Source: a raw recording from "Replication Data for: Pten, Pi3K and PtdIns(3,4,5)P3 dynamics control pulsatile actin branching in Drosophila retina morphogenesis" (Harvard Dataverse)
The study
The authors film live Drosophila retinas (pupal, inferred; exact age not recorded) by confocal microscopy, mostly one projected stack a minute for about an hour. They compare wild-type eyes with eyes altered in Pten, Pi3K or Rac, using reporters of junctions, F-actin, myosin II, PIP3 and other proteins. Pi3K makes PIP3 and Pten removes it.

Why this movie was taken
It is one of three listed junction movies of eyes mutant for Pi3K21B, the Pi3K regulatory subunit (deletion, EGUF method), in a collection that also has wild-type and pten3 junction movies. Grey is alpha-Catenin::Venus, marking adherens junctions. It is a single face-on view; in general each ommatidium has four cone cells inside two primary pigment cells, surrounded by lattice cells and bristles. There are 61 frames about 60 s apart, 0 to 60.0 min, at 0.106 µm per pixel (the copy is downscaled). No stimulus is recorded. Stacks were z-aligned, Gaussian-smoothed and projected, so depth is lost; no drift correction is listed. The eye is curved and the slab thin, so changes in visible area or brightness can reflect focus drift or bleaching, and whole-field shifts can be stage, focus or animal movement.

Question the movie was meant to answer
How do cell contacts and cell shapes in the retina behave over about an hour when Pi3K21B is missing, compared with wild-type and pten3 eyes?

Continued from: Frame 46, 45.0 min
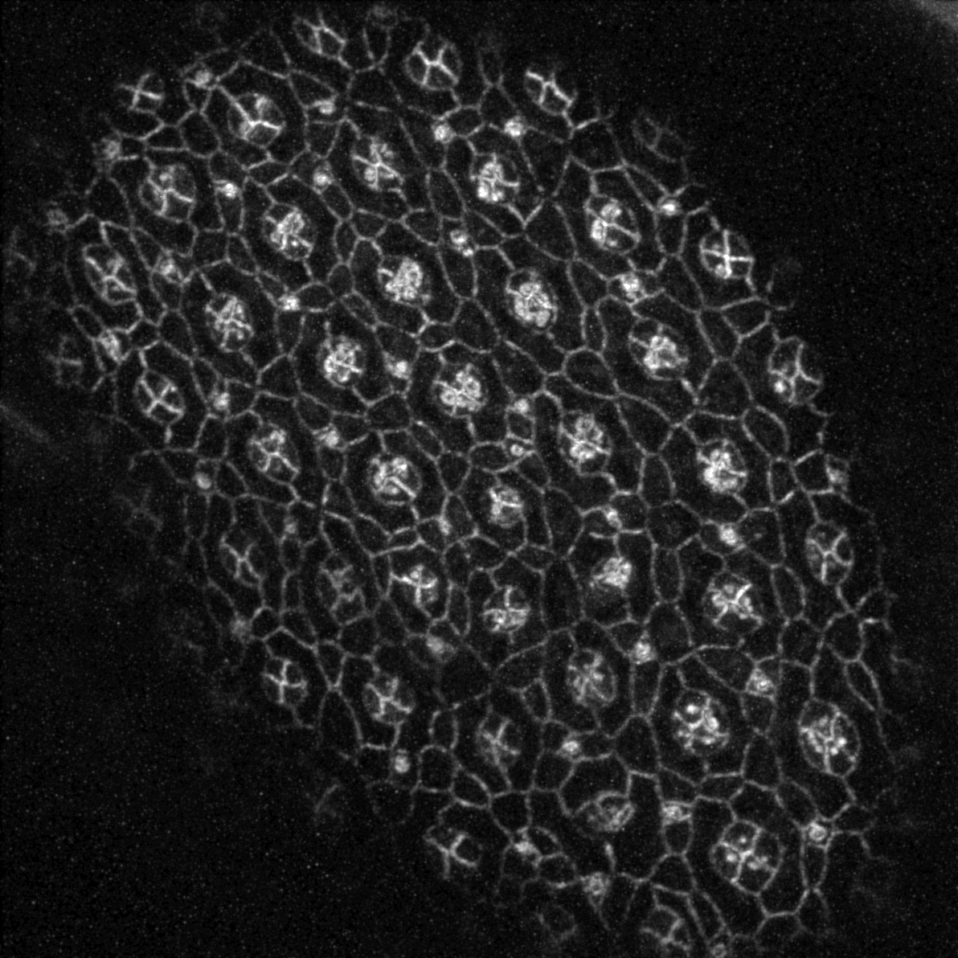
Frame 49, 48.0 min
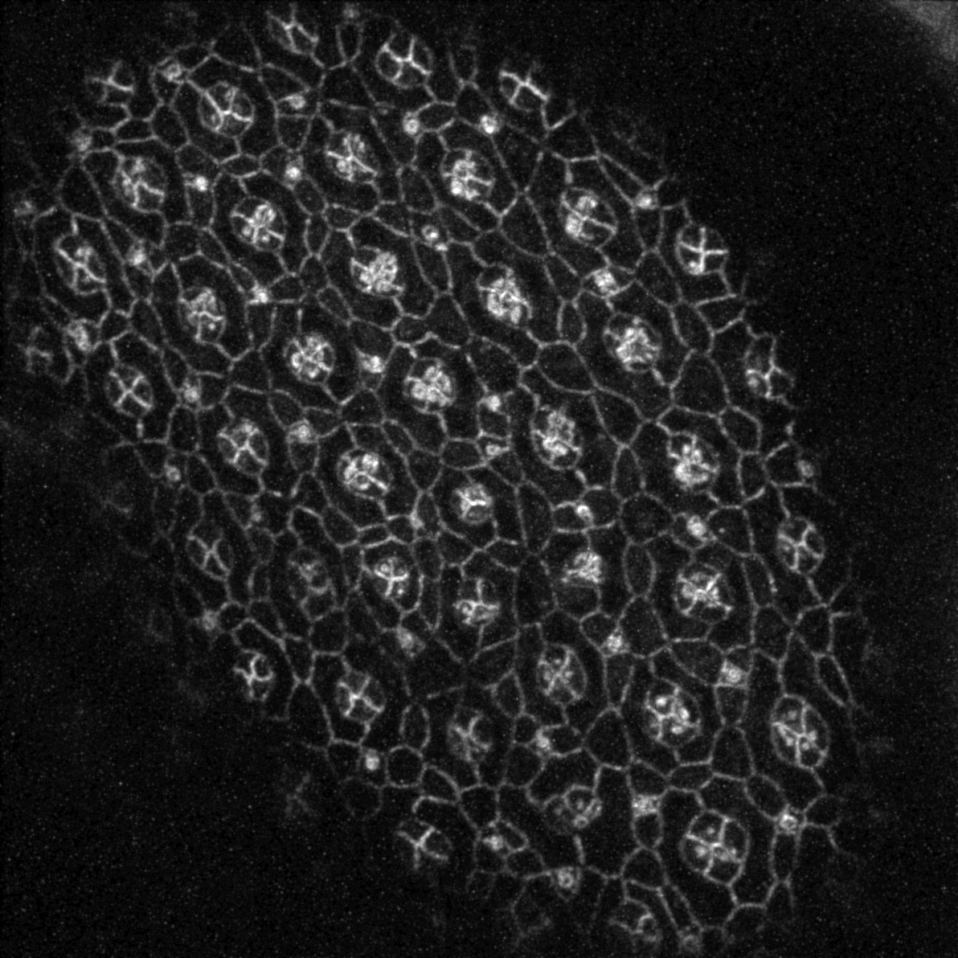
Contacts in the lattice are shifting slowly while staying joined without Pi3K21B. Below the three-armed ommatidium, a tall lattice cell borders the two primary pigment cells of the next ommatidium down. The outer end of the junction between those pigment cells now lies farther along that border than it did around 36 min. The lattice cell's contact with one pigment cell is therefore becoming shorter and its contact with the other longer. All three cells remain neighbours. The lens-shaped cell above the central quartet stays near its minimum size. The oval cell above the paired bristle foci keeps its shape even where its α-Catenin border looks patchy, so that patchiness need not mean a contact change.

The eye drifts steadily and almost uniformly. Cone–cone contacts stand out more plainly in the upper-left quartet and in the small three-armed ommatidium, while one upper-right marginal unit fades and the lower bristle ring narrows again. The bright spot in the right-margin ommatidium dims too. Slightly shallower sampling of the domed eye would explain these together, partly reversing the deeper view at 45 min. The three-armed junction persists, as expected if a cone cell is missing.

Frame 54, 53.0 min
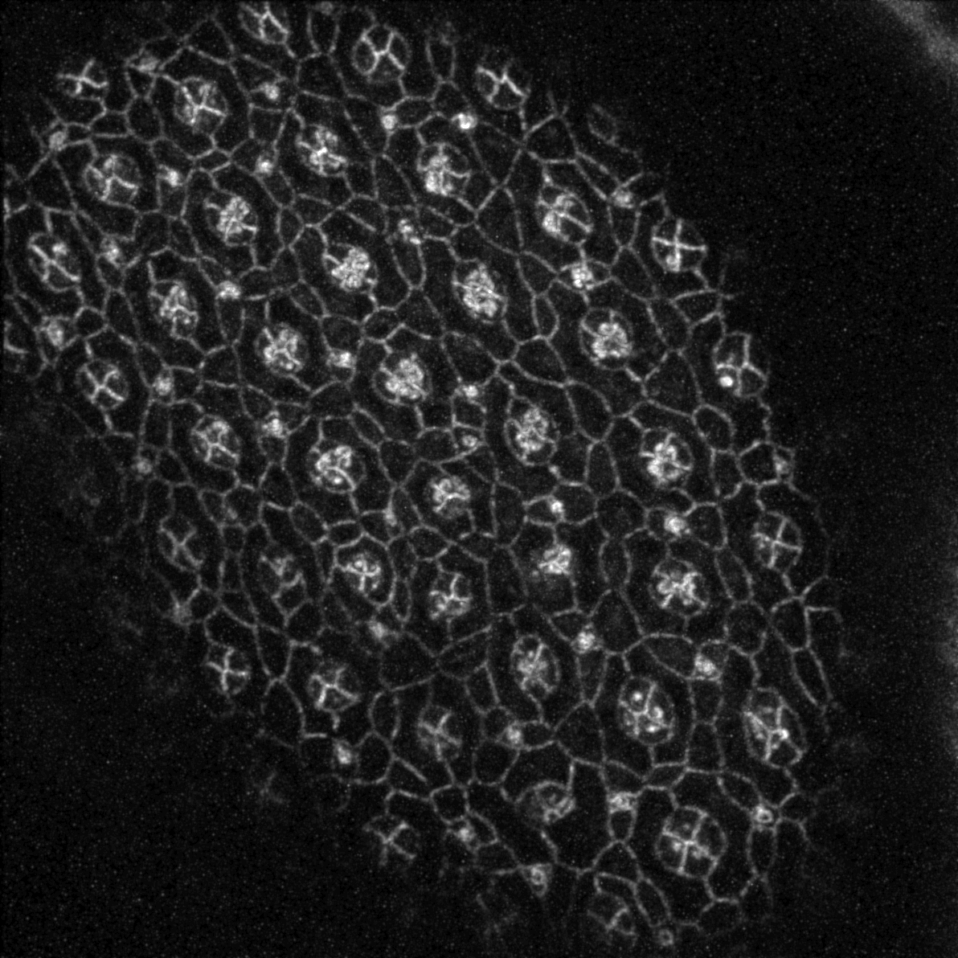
Lattice cells are expanding again in places without Pi3K21B. The lens-shaped cell above the central quartet reaches its smallest size near 51 min and has started to grow by 53 min, and the lattice cell beside the three-armed ommatidium enlarges by about a fifth over these five minutes. On the right of that ommatidium, the contact between a large oval lattice cell and a small cell of the bristle group has shortened noticeably since 48 min. Expansion and shortening therefore run side by side, and the α-Catenin outlines stay joined.

In a right-margin ommatidium, the compact α-Catenin-bright spot beside the cone junctions, dim at 48 min, returns at 49 min and is bright at 53 min. It was also there at 45 min, so a photoreceptor junction moving in and out of the slab is a likelier cause than a newly formed cluster. A small outline also emerges at the upper-right edge, and rings crowd the three-armed ommatidium again. Deeper sampling of those regions would explain all three as the eye drifts steadily sideways. The lower bristle focus varies in clarity from minute to minute, so its changes are flicker rather than remodelling.

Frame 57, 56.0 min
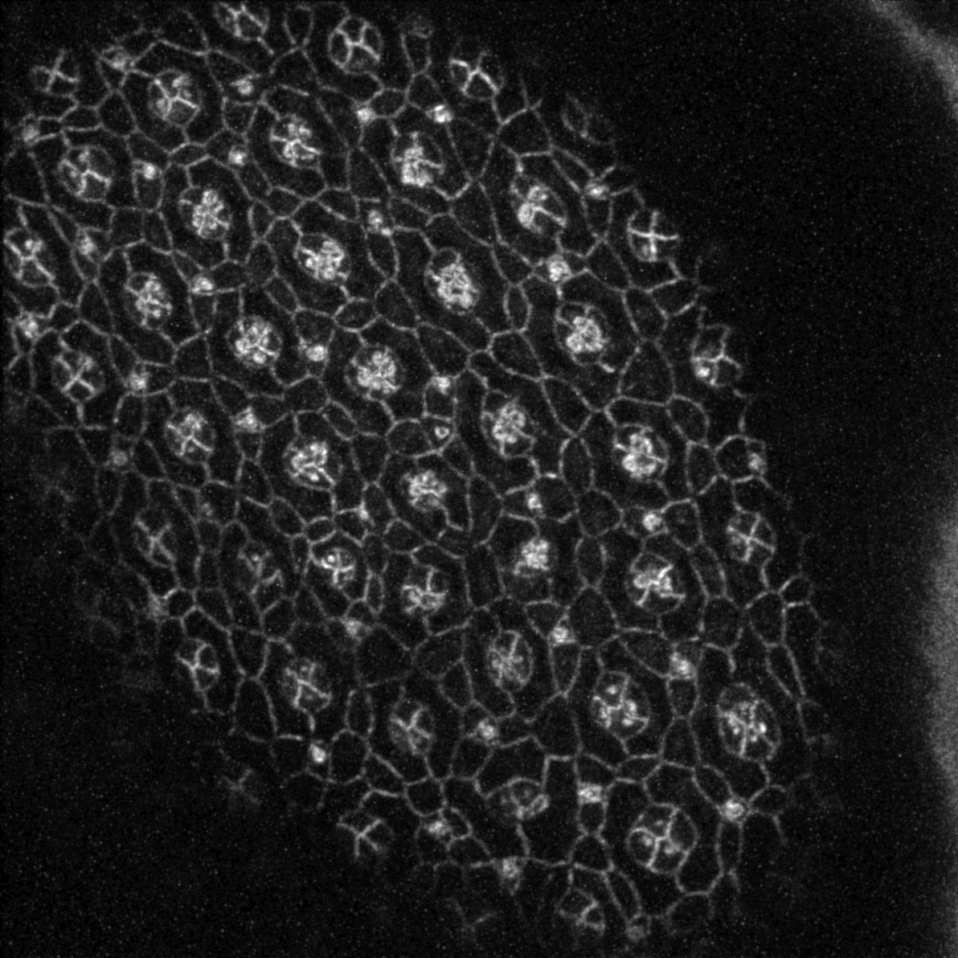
Contacts lengthen and shorten side by side in the lattice without Pi3K21B. The lens-shaped cell above the central quartet grows by about a tenth in three minutes as its long contacts bow apart, while the slender cell above centre loses roughly 15% of its area. Below the three-armed ommatidium, the junction between two primary pigment cells has slid farther along a tall lattice cell: the lattice cell's contact with one pigment cell is about half its length at 53 min, and its contact with the other lengthens. No α-Catenin contact detaches through 56 min.

The compact bright spot in the right-margin ommatidium persists at 55–56 min, while the cone contacts around it remain. An upper-left quartet shows a plainer cone cross and the upper-right edge unit dims, whereas a quartet at the lower-right margin shows more foci. A slight tilt of the domed eye during its steady sideways drift would account for these opposite changes.

The lower bristle focus stays an open ring from 54 to 56 min, steadier than the minute-to-minute flicker at 53 min, but its repeated earlier reversals still favour depth over remodelling. The three-armed cone junction persists.

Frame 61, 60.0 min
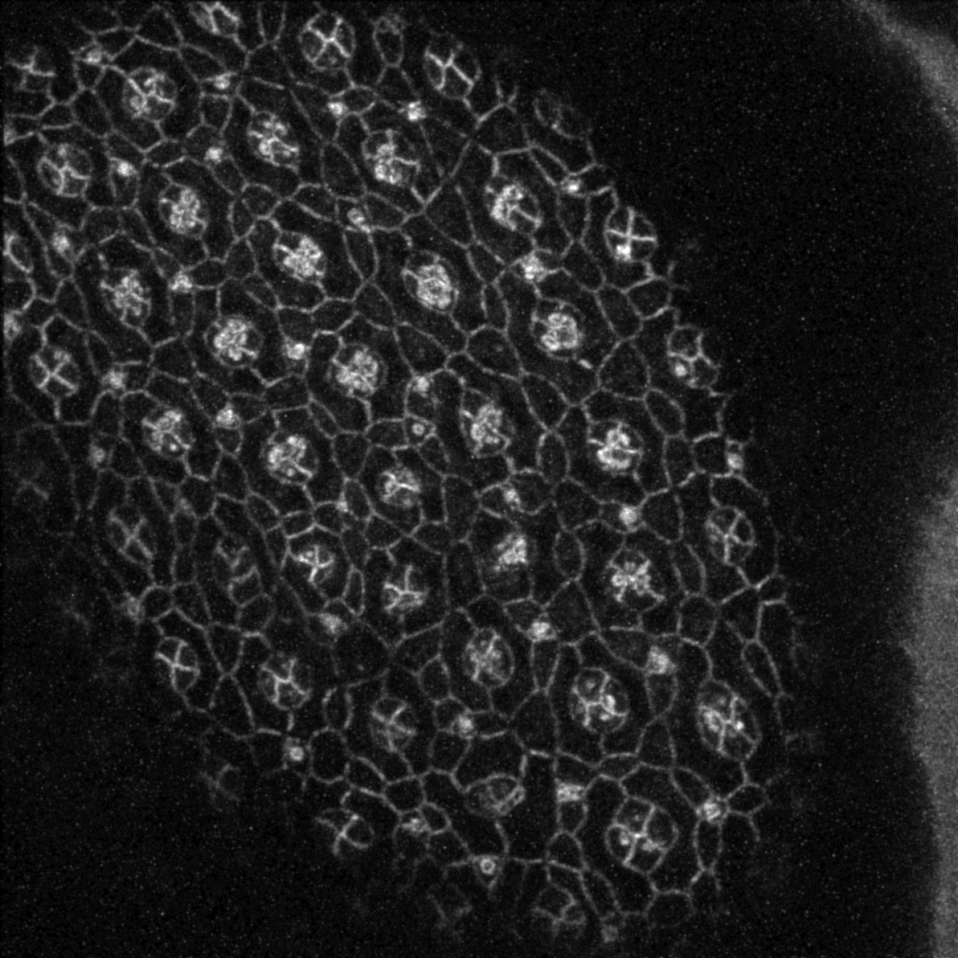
The lens-shaped lattice cell above the central quartet ends the hour re-expanded. It has grown by more than a third since its low near 51 min, to the size of its first peak near 10 min. Its expansions near 10, 34 and 60 min, separated by narrowings near 22 and 45–51 min, make a slow, irregular pulse in one cell without Pi3K21B. Other lattice cells change out of step with it, so a common depth shift cannot explain all of this. The contact between the large oval lattice cell and its small bristle-group neighbour is now about half its length at 48 min. α-Catenin contacts stay joined as the eye drifts steadily.

Bristle groups near the upper centre and lower margin open into small rings by 59–60 min, like the lower paused-open ring near the three-armed ommatidium. A bright spot beside the cone cross of an upper-right marginal unit, faint at 56 min, returns. Small, uneven depth changes probably explain these. The three-armed cone contact persists.

The movie therefore shows stable adhesion together with continuing local expansion and shortening. Losing Pi3K21B does not abolish expansion here. Whether it weakens the PIP3–Rac-driven part cannot be told without imaging PIP3 or actin, or comparing many eyes with wild-type and pten3.

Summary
The pupal fly retina is a sheet in which cone quartets, primary pigment cells, lattice cells and bristle groups are held together by α-Catenin junctions, which couple cadherin adhesion to actin. In other work on this tissue, actomyosin shortens lattice contacts and branched actin, promoted by PIP3 and Rac, lengthens them again. Without Pi3K21B, the network here stayed joined for the full hour while individual lattice cells kept changing size. A lens-shaped cell expanded by 10 min, narrowed by 22 min, partly re-expanded by 34 min, narrowed again by 45–51 min and was back at its first peak by 60 min, a swing of about a quarter to a third in area. Other cells changed out of step with it. Beside a slender cell above centre, one short contact collapsed by about 16–20 min and a new one, between different cells, was present by 33 min, so one small neighbour exchange probably occurred. Cone contacts persisted, including a three-armed junction in one small ommatidium. The largest movements, such as those at 14–15 and 33–34 min, carried the whole eye as a sheet. Photoreceptor-like rings and bristle foci appeared and faded mainly as a curved eye passed through the imaged slab (for example, 7–9 min), so they probably do not report junction assembly.

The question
The movie answers this partly. Without Pi3K21B, contacts stay continuous for an hour, yet they still shorten and lengthen: among 35 well-outlined lattice cells, apical area varied by a median of about 37% between its extremes, with almost no correlation between cells, so focus alone cannot explain it. Pulsing is therefore not abolished. Whether it is weakened is less clear. Measured the same way, typical area fluctuation was about 7.5% in this eye and 7.7% in a second Pi3K21B eye, against 9.1% and 9.6% in two wild-type eyes and 8.2% in one pten3 eye, where only 11 cells could be used. The direction fits a modest reduction, but the eyes are few, cell sizes and probably ages differ, and depth changes add noise. Contact lengths tracked in many age-matched eyes of the three genotypes would settle it.

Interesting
First, the small ommatidium with a three-armed cone junction probably lacks a cone cell; the arrangement is visible at 0, 34 and 60 min. It could reflect failed recruitment or earlier loss, and one case may be chance. Counting cone cells with Cut staining across many mutant and control eyes would test this.

Second, the junction between two primary pigment cells below that ommatidium slides along a tall lattice cell, clearest from 36 to 60 min. The lattice cell's contact with one pigment cell falls to less than half its length, while its contact with the other grows. Pulling by one pigment cell or expansion of the other would both fit. I am confident of the sliding, not its cause; imaging myosin and F-actin there would separate these.

Third, lattice cells differ widely in apical size and shape: small rounded cells sit beside broad polygonal ones, and this persists to 60 min. One wild-type eye has a more regular lattice of slender cells, but another also has many small rounded cells, so age or eye region may matter as much as genotype. Age-matched controls, lattice cell counts and filming for many hours would separate these.

